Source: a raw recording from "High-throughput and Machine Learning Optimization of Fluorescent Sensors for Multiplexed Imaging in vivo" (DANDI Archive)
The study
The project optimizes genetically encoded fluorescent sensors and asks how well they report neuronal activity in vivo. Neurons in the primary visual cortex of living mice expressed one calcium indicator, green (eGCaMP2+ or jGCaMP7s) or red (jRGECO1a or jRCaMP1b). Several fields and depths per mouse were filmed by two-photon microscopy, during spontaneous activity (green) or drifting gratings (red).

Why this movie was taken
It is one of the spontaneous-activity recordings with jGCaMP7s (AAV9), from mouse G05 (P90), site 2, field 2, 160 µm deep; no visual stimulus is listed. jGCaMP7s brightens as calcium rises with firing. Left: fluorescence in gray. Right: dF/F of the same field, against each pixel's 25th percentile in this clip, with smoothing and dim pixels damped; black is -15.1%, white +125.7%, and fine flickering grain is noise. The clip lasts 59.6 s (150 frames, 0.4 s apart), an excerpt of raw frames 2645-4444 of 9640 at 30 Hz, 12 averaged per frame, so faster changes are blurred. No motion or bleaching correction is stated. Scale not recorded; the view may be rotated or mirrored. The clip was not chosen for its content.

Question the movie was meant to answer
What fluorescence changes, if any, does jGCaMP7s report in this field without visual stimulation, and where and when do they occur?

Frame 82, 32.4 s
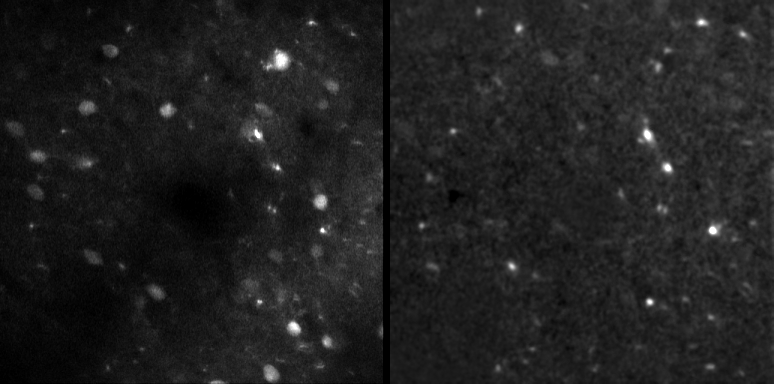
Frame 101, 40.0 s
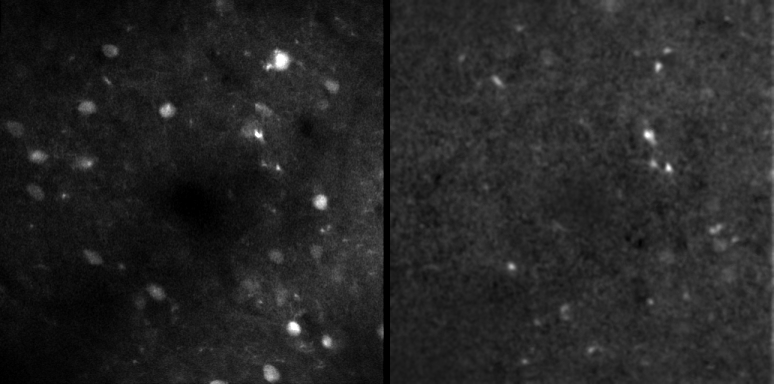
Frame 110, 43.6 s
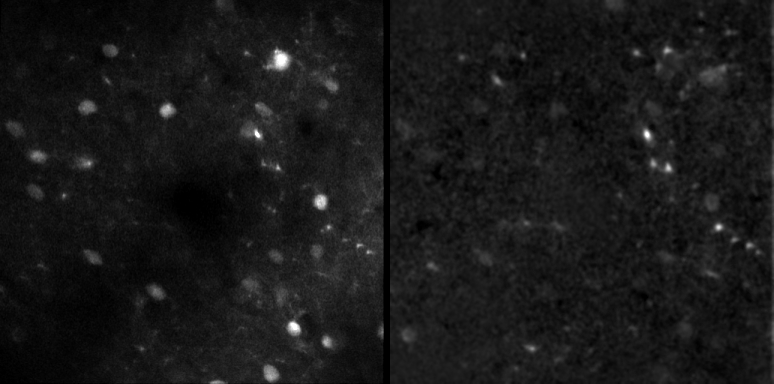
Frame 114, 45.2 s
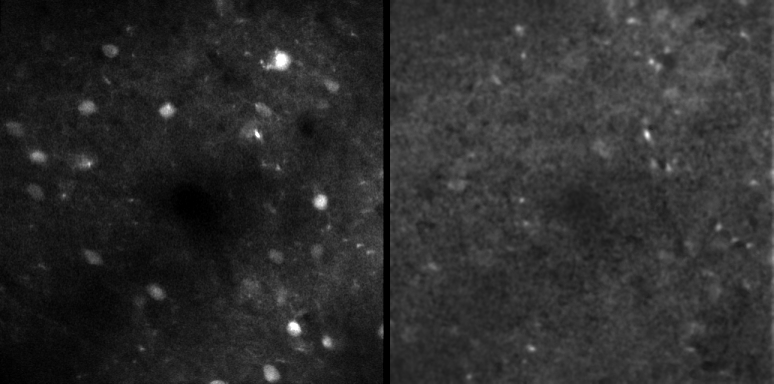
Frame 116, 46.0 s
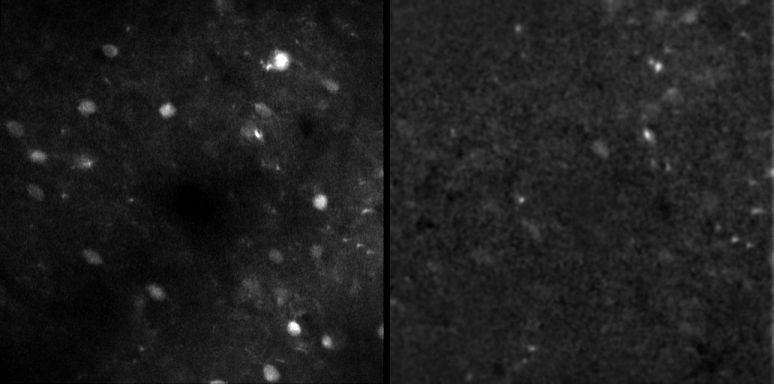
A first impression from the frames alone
The upper site appears linked to two different lower sites at different times, suggesting a branch or two crossing neurites. Seen: during the plateau (28.8-35.6 s) a faint bridge runs from the upper site to the main lower site. At 56.0-56.4 s a faint tail instead runs more steeply toward the smaller neighbouring spot that became distinct at 40.0 s, while the main lower site is not lit. At 47.6 s the main lower site is strong without that spot. Inference: a single unbranched axon does not easily give these alternating pairings. A branch point near the upper site with branch-specific activity, or two neurites overlapping there, fits better.

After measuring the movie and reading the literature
Apparent nerve-fibre fork is probably several separate sources
A bright spot in mouse visual cortex that seemed joined to two different lower spots at different times is really two touching sources, and the four spots rarely start flashing together (2 of 31 comparisons), so neighbouring separate fibres are likelier than one forking fibre, although the joining lines themselves are too weak to prove either.

What could not be shown comes first. Whether any spots are physically joined needs a z-stack or sparse label, which do not exist here. The two faint lines that suggested a fork do not stand out: among 208 other spot pairs in this field, ridges as strong occur with P=0.14 for the bridge and 0.11 for the tail. Light is present on both above baseline and mostly above nearby controls, at different lateral positions, but it may be scatter or unrelated neuropil. The tail is also not only late: it is 5.4-5.7 grey levels in frames 73-95, against 6.0-7.0 in 132-150.

What is seen is that the upper spot is two touching sources. UR lights alone at frame 47, UL alone at 138-140, and at 53 they lie side by side about 6 px apart. The changing direction of the upper spot therefore partly reflects which source is lit. M and S alternate broadly as the reader said, though S starts near 36.6 s and is faint rather than absent at 47.6 s.

Do the spots start together, as parts of one conducting fibre should? Among UL, UR, M and S, onsets coincide within one frame in 2 of 31 comparisons, with about 2.9 expected by chance. UL-S, UL-M, UR-S and M-S share none. Along one visible neurite in another recording the same detector finds shared onsets, but that control has only two shared events.

Measurements against a simple picture: UR and M both step at frame 85, 2 of 6 UR onsets fall within two frames of M (P=0.11), and the UR-onset map includes M. The tail steps with UR and not with UL or S, whereas regression tied it to UL. So I cannot draw which fibre goes where.

My reading, an inference, is several separate sources crowded or overlapping in the plane (about 65%). UR and M as one partly local process is the main rival (15%); a true fork is about 6%. Neurite identity and mechanism are untested. The claim covers these four spots in one movie.

The processing matters. Each frame averages 12 raw frames, which hides order within 0.4 s; clipping covers UL in 65 of 150 frames and can hide its onsets; a single optical plane merges sources at slightly different depths; and 1,800 of 9,640 raw frames give only 4-6 onsets per spot. Averaging could create false coincidence, but not onsets separated by seconds.

The record says nothing on this. Mixing of adjacent neurites is standard knowledge (nearest opened: PMC8815790), as is grouping by timing; within-process heterogeneity is also published. Nothing is left as new.

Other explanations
1) UR and M belong to one process with partly local events, UL and S being separate (about 0.15). For: shared step at frame 85, 2 of 6 within two frames, UR-onset map includes M. Against: UR steps alone at 47 and 58, M alone at 61 and 70-71.
2) One forked neurite with branch-specific activity reaching M and S (about 0.06). For: two line positions; tail and bridge both step with UR. Against: UR-S 0 of 6, M-S 0 of 4, UL-S 0 of 5; the lines are not significant links.
3) One process carrying all four spots, each with mostly local events (about 0.06). For: bouton heterogeneity on one axon is published. Against: there most transients in the example pair were shared, here 2 of 31.
4) Non-neuronal or otherwise unidentified microdomains (about 0.03): promoter and cell type are not in the record.
5) One unbranched process firing as a unit (about 0.01): separate onsets at 47, 58, 61, 70-71, 119, 134, 138 argue strongly against it.
The remaining 0.04 is left unassigned.
Not exclusive with these: bridge and tail as scattered light, defocus or unrelated neuropil instead of a process. This is a live possibility. Motion smear is unlikely given drift within 0.25 px, though motion inside each 0.4 s average was not measured.

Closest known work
Nearest: PMC8815790 (passages opened): laterally or axially adjacent neurons, axons and dendrites mix into one trace and create false transients. Same: two sources taken for one. Differs: an unmixing method centred on somata. Nothing is left as new beyond this one example.
PMC12121936 (passages opened): axon ROIs grouped by high correlation (r about 0.8), low maximum correlation taken as probably not the same axon. Same test logic; differs: hippocampal axons, a toolbox.
PMC12488484 (passages opened): boutons on one identified axon have some unique transients. Same: neighbouring spots differ; differs: continuity of the axon was seen there.
PMC6821494 (passages opened): branch-specific sustained dendritic calcium lasting up to seconds, often after global events. Same: local long signals; differs: simultaneous imaging of long contiguous dendrite with soma or trunk as reference.
PMC6664352 (review, passages opened): bouton variability and apparent branch-specific signals that need trunk data.
PMC10441480 (passages opened): sensor paper, no comparable result seen.

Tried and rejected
- Ridge test of both lines against 208 spot pairs: did not support either as a special link. It replaces my earlier reading that local halo controls alone made them real lines.
- Onset-triggered steps on the lines: tail follows UR, bridge follows UR, M and UL weakly; does not fit a clean two-crossing-fibres drawing.
- Pixel regression: bridge unassigned because of collinear plateaus and clipping; tail loads on UL, in conflict with the onset test.
- NMF, 4 and 6 components: the 4-component fit lumps the upper site with M; the 6-component fit separates them, and S, but components mix. Weak support only.
- Unclipped flank pixels for hidden UL events: too little signal.
- Distance statistics: low correlation is general, so context only.
- In a check the two peaks found at the upper site correlated at 0.97; both lie on UR and UL was not detected. Finer detection separates UL from UR (0.01 and -0.06).
- First script failed on a missing module.

